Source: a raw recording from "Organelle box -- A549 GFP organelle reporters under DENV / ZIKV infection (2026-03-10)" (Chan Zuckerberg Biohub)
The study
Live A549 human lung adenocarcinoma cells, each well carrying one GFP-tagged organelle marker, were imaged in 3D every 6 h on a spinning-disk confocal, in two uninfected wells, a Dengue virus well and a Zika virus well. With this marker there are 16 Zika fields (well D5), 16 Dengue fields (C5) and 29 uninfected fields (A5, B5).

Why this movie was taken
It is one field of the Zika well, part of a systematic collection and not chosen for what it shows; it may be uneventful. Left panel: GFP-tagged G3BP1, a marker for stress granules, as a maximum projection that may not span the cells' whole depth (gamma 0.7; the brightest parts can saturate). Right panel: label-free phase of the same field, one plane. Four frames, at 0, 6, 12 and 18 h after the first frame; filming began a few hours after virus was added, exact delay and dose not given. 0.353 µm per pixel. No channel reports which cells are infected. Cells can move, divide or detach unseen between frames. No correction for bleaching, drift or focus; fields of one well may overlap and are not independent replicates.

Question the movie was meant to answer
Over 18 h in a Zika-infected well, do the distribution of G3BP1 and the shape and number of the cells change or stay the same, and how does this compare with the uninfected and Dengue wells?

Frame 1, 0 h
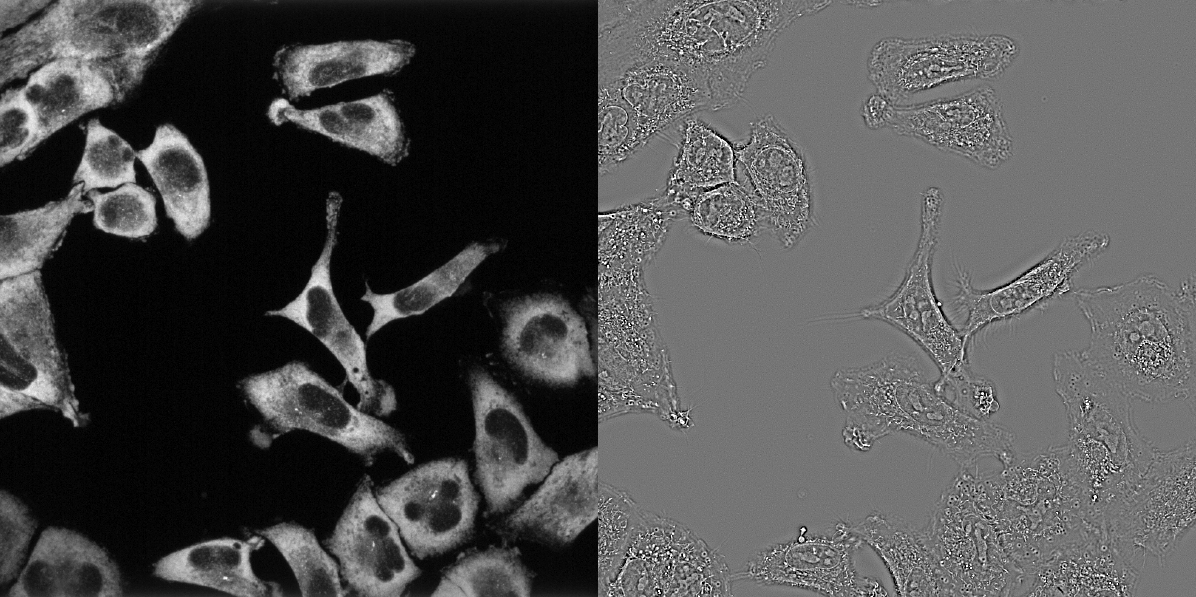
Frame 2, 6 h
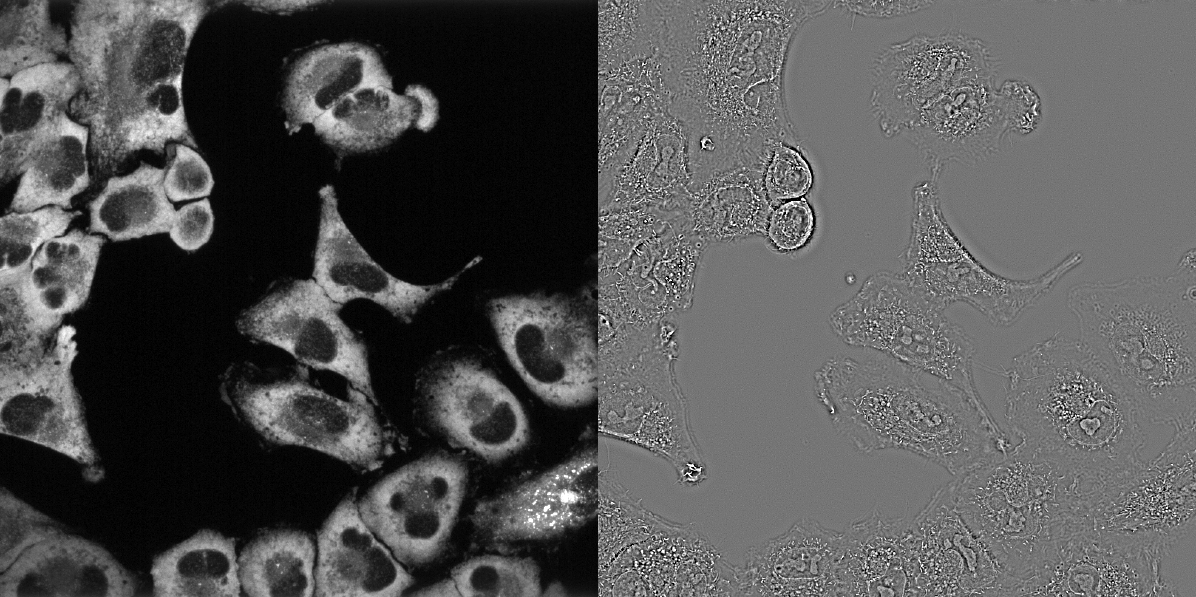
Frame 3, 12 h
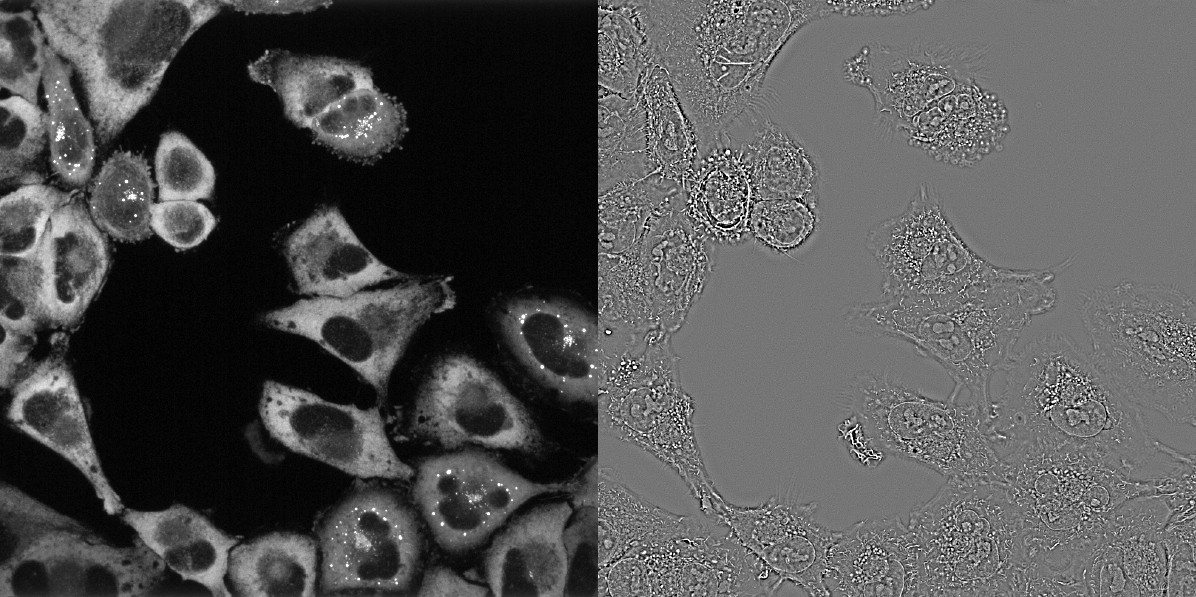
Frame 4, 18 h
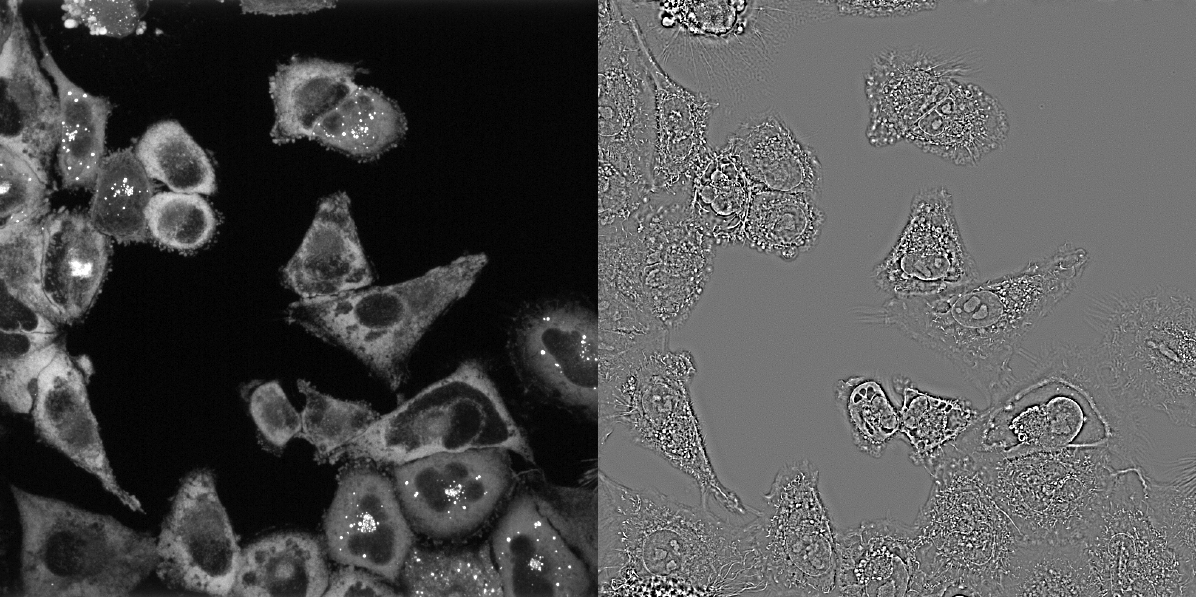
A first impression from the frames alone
Possible sequence in one cell: lobed nucleus around a cytoplasmic zone, then a crescent nucleus, then a compact G3BP1 mass inside the concavity, without a visible dispersed-granule stage. Seen: at 6 h a cell at about this place has several nuclear lobes arranged in an arc. At 12 h a cell here has a crescent nucleus around a G3BP1-filled or slightly paler zone and no granules. At 18 h one irregular bright mass fills that zone, the surrounding G3BP1 is dimmer, and the nuclear outline is hard to read. Its irregular, confluent shape differs from the separate round granules in the adjacent responders at the same time. Inference: this may be a second route of G3BP1 condensation, seeded at a juxtanuclear compartment (viral replication site, centrosomal aggregate or aggresome) rather than through scattered granules. Fusion of ordinary granules within the unseen 6 h is the main alternative. Identity from 6 to 12 h is uncertain.

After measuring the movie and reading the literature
Stress-granule protein clumps beside dented nuclei
Seven cells in three of four virus-well fields, and none seen in two uninfected fields, end with one large irregular clump of the stress-granule protein G3BP1 beside the nucleus; a faint patch was there 6 h earlier in three of the seven, and the film cannot tell whether clumps form on the spot or from small granules that gather.

The tests that would decide the mechanism, closely spaced frames, a viral or centrosome marker and unsaturated z-stacks, cannot be run on these files. What follows separates what is seen from what is inferred.

Seen. The described cell is real. At 12 h it has a crescent nucleus around a paler zone with a smooth centre about twice as bright as its surround and no bright granule. At 18 h a single irregular mass of 21 µm² lies about 2 µm from that centre and holds every very bright pixel of the cell; the other cytoplasm is dimmer. Place, neighbours and nuclear side match between 12 and 18 h, so this step is very probably one cell; the 6 h link is likely but unproven.

How often. By eye, unblinded, seven cells carry such a mass at 18 h: one here, two in ZIKV_13, four in DENV_1 (one dim). ZIKV_5 shows mainly separable granule clusters. Two uninfected fields show none in eight frames, although dented and lobed nuclei are common there. There is one well per virus, so the association is with these wells.

Before the mass. Three of the seven had a core at that site 6 h earlier, two measured and one by eye. Two had no measurable core (DENV_1 (465,256), ZIKV_13 (515,190)). Two are unresolved, and near one of them a cell with scattered granules stood at 12 h. Two main-movie cells also speak against a granule-free route: one at (567,496) has a mass and many granules together at 6 h, and one near (362,542) has core and granules at 12 h, then a clump of distinct granules at 18 h. A continuum with one favoured central site explains all this as well as two routes do.

Could processing produce it? Not the concentration of G3BP1. But maximum projection, reduced size and saturation (65% of the mass) can make packed granules look like one body, so confluence is not shown.

Inferred. The geometry fits the published Zika and Dengue viroplasm, a torus with the centrosome at its core beside a concave nucleus, which behaves as an aggresome in A549 cells. Condensation at or near that core is plausible, untested. The faint core alone may be cytosol in an organelle-packed ring.

Literature. The nearest opened result places G3BP1 at Zika replication complexes in fixed Huh7 cells (PMC6613768); an A549 study found G3BP1 not enriched in replication organelles (PMC10830107). What is left as new is the live before-and-after view in a few cells. The record reports no result. Verdict: sound observation, modest novelty, route and cause open.

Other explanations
1. Ordinary stress granules that gather and fuse at the centre within the unseen 6 h: about 40% as the whole explanation of the masses, and compatible with a favoured site. For: main cell near (362,542) has core plus scattered granules at 12 h and a tight granule clump at 18 h; a main-movie cell at (567,496) at 6 h has a bright mass together with many granules; DENV_1 masses are fringed by fine granules; saturation and projection hide substructure. Against: the main cell shows no granule at 12 h and no leftovers at 18 h.
2. Aggresome that traps G3BP1 or its GFP-tagged form, rather than an RNA condensate: not separable here, about 25% as the nature of the mass.
3. The faint 12 h core is only cytosol filling a hole in an organelle-packed zone: about 50% for the core. It cannot give the bright 18 h mass.
4. Projection, focus, rounding or death making the mass itself: under 5%; the cell stays spread in phase, neighbours are not brightened. Projection and saturation COULD make packed granules look confluent, which is why confluence is not claimed.
5. A well effect other than virus: not excluded.

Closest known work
Nearest: PMC6613768 (opened): fixed Huh7; G3BP1 localises with Zika replication complexes and envelope protein; about 10% of infected cells have SG foci. Same: G3BP1 at the viral compartment. Left as new: a before/after view in live A549 cells of a faint core followed by a compact mass (3 of 7 cells), also in a Dengue field, with viral identity of the site untested.
PMC10830107 (opened): A549 RNase L-KO, Zika 24 h, 10% with canonical SGs, G3BP1 NOT enriched in replication organelles. Partly conflicts.
PMC8699624 (opened): toroidal Zika/Dengue viroplasm, centrosomal core, concave nucleus; no G3BP1 in the passages read.
PMC13288479 (opened): Zika/WNV aggresome at the MTOC in A549; G3BP1 only as SG marker in WNV cells in the passages read.
PMC10754076 (opened): live imaging of Zika compartments converging beside the nucleus; no G3BP1 in the passages read.
PMC7008361 (abstract only): RNase L bodies, small punctate.
PMC12282152 (abstract only): an arterivirus recruits G3BP1 to replication sites without canonical SGs.
PMC5066959 (abstract only): rabies SGs closely connected to viral factories.

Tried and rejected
A core-versus-ring detector picked up nuclear edges and cell borders in every movie, uninfected included; its counts are not used. So there is no automated, unbiased count of faint cores, and their absence in uninfected cells is by eye only. A stricter smoothed detector recovers the masses but also granule clusters and cell edges; uninfected hits (U1_8: 1, 2, 1, 0; U2_5: 1, 1, 4, 5 over the four frames) look like edges, tips or thick cytoplasm, none a juxtanuclear mass. It missed the dim ZIKV_13 mass at (516,185), counted by eye and ring profile (0.49 against 0.18-0.24). Fixed-threshold bright objects >=30 px also occur in bright thick cells, uninfected too. My DENV_1 12 h ring centre (105,90) gave a flat profile (0.18 to 0.24); by eye the patch lies to its right, so that precursor is unmeasured. Cores without a bright mass also exist: DENV_1 18 h (180,118), 0.39 against 0.16, and a weak one at (393,237), about 0.15 against 0.10. ZIKV_3 and DENV_4 could not be opened (limit).

